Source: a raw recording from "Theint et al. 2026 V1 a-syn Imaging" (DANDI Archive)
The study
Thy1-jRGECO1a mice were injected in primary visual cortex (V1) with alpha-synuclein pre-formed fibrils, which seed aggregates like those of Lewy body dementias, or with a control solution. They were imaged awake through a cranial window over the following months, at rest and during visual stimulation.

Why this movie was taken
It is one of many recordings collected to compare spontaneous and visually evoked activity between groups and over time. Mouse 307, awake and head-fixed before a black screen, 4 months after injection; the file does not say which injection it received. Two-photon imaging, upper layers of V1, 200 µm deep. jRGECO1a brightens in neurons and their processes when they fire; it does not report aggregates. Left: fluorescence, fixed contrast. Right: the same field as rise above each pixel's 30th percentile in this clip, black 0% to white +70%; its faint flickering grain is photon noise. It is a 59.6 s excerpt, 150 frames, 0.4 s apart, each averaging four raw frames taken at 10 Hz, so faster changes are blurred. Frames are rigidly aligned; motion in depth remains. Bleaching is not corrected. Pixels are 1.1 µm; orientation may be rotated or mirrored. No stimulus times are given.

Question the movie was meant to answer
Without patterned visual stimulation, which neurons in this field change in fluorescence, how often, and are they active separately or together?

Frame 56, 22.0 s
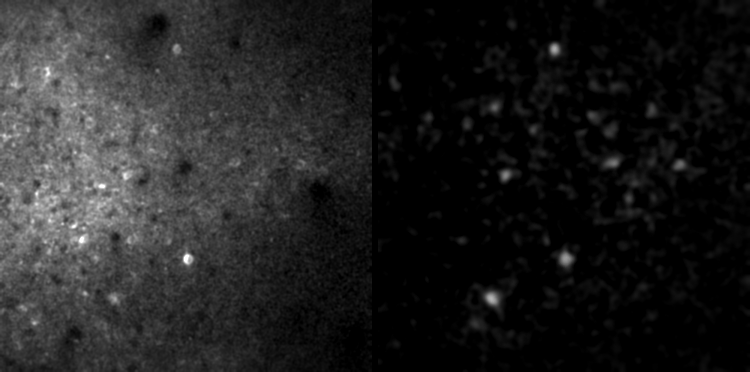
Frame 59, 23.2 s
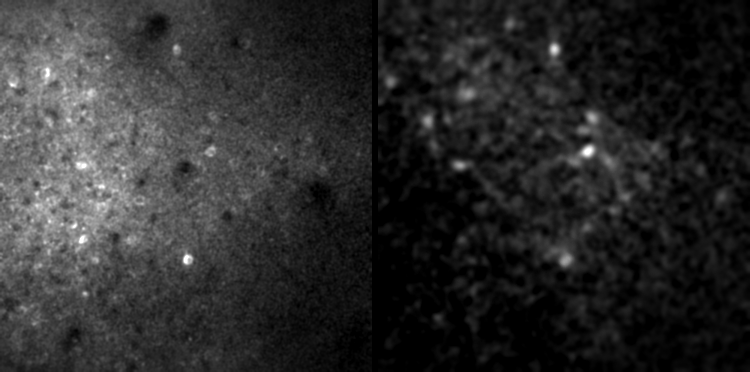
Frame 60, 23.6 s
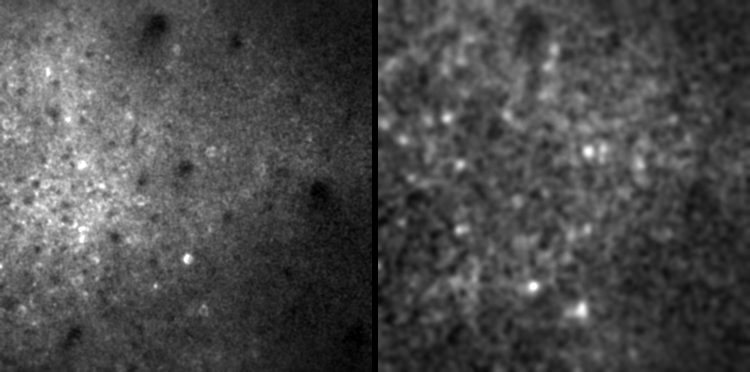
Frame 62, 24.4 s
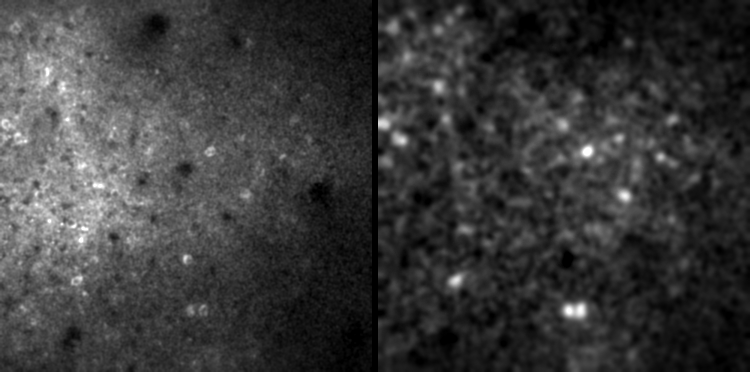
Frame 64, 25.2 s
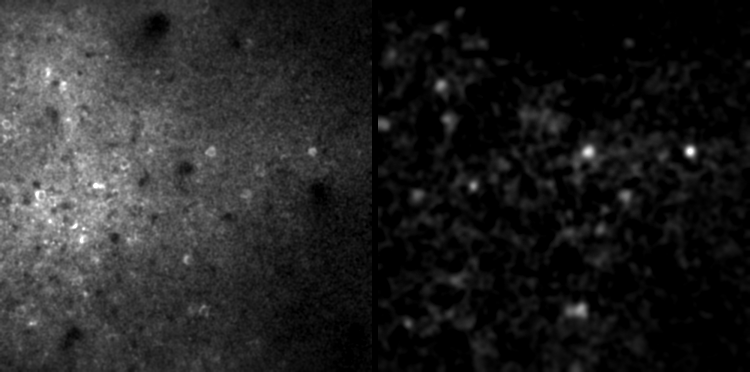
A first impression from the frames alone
One neuron may fire at near-regular intervals of about 6 s. Seen: the notes place this soma's strong episodes at 0.8-1.2, 21.2, 27.6, 34.0, 40.0 and 46.0 s. The last five onsets are 6.4, 6.4, 6.0 and 6.0 s apart, at 0.4 s resolution. The notes list the times but never remark on the spacing. The first episode precedes 21.2 s by about three such intervals, with no strong firing noted between, and none is noted near 52 s. Established: sparse spontaneous layer 2/3 firing is usually irregular. Inference: a slow intrinsic or network cycle, a repeating bodily event, or an unlisted rig event could pace it. Caution: there are only five onsets, picked after the fact from many cells; the 34.0 s bout is long, and weaker events could fill the gaps.

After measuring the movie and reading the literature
Five evenly spaced neuron bursts, probably chance
In a one-minute clip, one visual-cortex neuron of 24 active enough to test fired five strong bursts about six seconds apart, but smaller bursts filled the gaps, the beat was absent before and after, and a run this regular would turn up by luck in about one in nine searches across five such clips.

The decisive tests, a whole-session 10 Hz trace and behavioural logs, could not be run; what follows concerns one cell in one minute.

The neuron is easy to recognise: a ring-shaped soma on the bright side of the field, the upper of two cells that light up at 0.8 s. Its brightenings are its own. The tissue around it stays flat, and neither image shift nor focus changes noticeably at those moments.

The first reader's times are right. Strong bursts begin at 20.7, 27.2, 33.8, 39.7 and 45.7 s, with intervals of 6.53, 6.58, 5.87 and 6.05 s, a variation of 5% that survives 12 of 12 ways of measuring the cell. But it does not fire only then. Bursts about 60-65% as high follow at 22.4, 28.4 and 36.4 s, and smaller ones come at 4.8, 10.4, 26.0 and 41.2 s. Counting them removes the regularity (all peaks, CV 0.63). The beat also fails at all four predicted flanking times.

Is it more than luck? For this cell, random rearrangements match it in only 0.1-0.4% of trials. Corrected for the 24 testable cells in this movie, the chance is 1.5%, which speaks against my reading. Over five movies and 128 testable cells, 0.11 such cells are expected and one was found. The pattern was picked afterwards from many possible ones, which no shuffle corrects. None of the five other movies has a comparable run, although planted rhythms are recovered 97% of the time. The neuron could not be re-identified at 3 or 5 months.

No pacemaker is visible. None of the 281 other cell candidates joins more than three of the five bursts, and field-wide signals show no marked change. Larger bouts are not followed by longer pauses, though only four gaps can be compared. A weak 6.7 s component is shared with the population, but the correlation weakens without neuropil subtraction and is common among other cells. A 4 s display cycle is plain in the grating movie, so a strong rig rhythm would have been seen; a mild bodily rhythm cannot be excluded.

Averaging four raw frames could merge quick sub-bursts but not create bursts 6 s apart. The short excerpt could, however, make a chance run look lasting.

Irregular awake firing is the established expectation (PMC4492006). The nearest opened result reports periodic V1 cells with periods over a minute (PMC10781645). The source paper could not be opened. Inference: an ordinary bursty neuron with a chance run of even spacing, about 80% likely.

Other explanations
1) Transient intrinsic pacing (burst then slow recovery): about 8%, mechanism untested. For: cell-specific, p=0.015 in this movie. Against: sizeable bursts come 0.8-1.2 s after strong peaks (22.4, 28.4, 36.4 s), and larger bouts are not followed by longer gaps (area against gap r=-0.47, only 4 gaps; the largest bout precedes the shortest gap).
2) Network, arousal or bodily cycle: about 8%. For: cell, population and image-similarity trace share a weak 6.7 s line; 0.1-0.25 Hz correlation |r| about 0.67, circular-shift p=0 of 117, phase-randomised p 0.03-0.04. Against: without neuropil subtraction p is 0.06-0.16 and the cell ranks 80th-223rd of 282; event-triggered means stay within about 1.3 null SD. No behavioural record is available, so this is not excluded.
3) Rig or visual event: about 2%. The grating movie shows its 4.0 s cycle as 24% of global power and a 10-point folded swing; the main movie has no comparable line. A weak event affecting one cell would be missed.
4) Motion, focus, display or processing artefact: about 2%. Residual shift <=0.4 px, image similarity changes <=0.03 at events, 12 of 12 ROI variants agree. Four-frame averaging to 0.4 s and smoothing cannot create separate bursts 6 s apart, but they limit timing precision and may merge sub-bursts. Excerpting 59.6 s of a 300 s recording could make a short chance run look like a lasting rhythm. The 30th-percentile display baseline can hide weak intervening events in the right panel.

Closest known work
Nearest opened: PMC10781645 (passages read). A fraction of mouse visual-cortex cells in darkness has ultraslow periodic calcium activity without organised sequences. Same: individually periodic V1 cells without visual input. Differs: spectral peaks of 0.015 and 0.011 Hz (about 70-90 s; the latter for visual cortex) in 30-60 min sessions. Left as new: only a possible ~6 s period, in 1 cell and 5 events, not established.
PMC4492006 (passages read): awake rat superficial pyramidal neurons fire irregularly, CV >1. This is the ordinary expectation. Differs in species and indicator.
PMC8643497 (passages read): fibril-seeded mice, awake somatosensory layer 2/3, raised spontaneous and whisking-related activity. Same disease-model class; differs in region and seeding; passages read do not mention periodicity.
PMC8853659 (search opening only): diverse pupil-linked arousal effects; a lead for rival 2.
PMC7468258 (search opening only): slow afterhyperpolarisation in layer 5 pyramidal cells; a lead for rival 1.

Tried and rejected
Field-wide pacing by event-triggered means, coincidence counts and circular shifts: nothing beyond the null. Bandpassed anticorrelation with the global signal: strong under circular shift, weaker with raw traces and common among other cells, so rejected as specific pacing. Frame-index peak CV (0.072) replaced by half-rise CV because the 34 s plateau biases the peak; this choice favours regularity. Registration to the other mouse-307 movies failed. Burst size predicting the next gap: not seen. Not possible: full-session 10 Hz test, behavioural phase test.

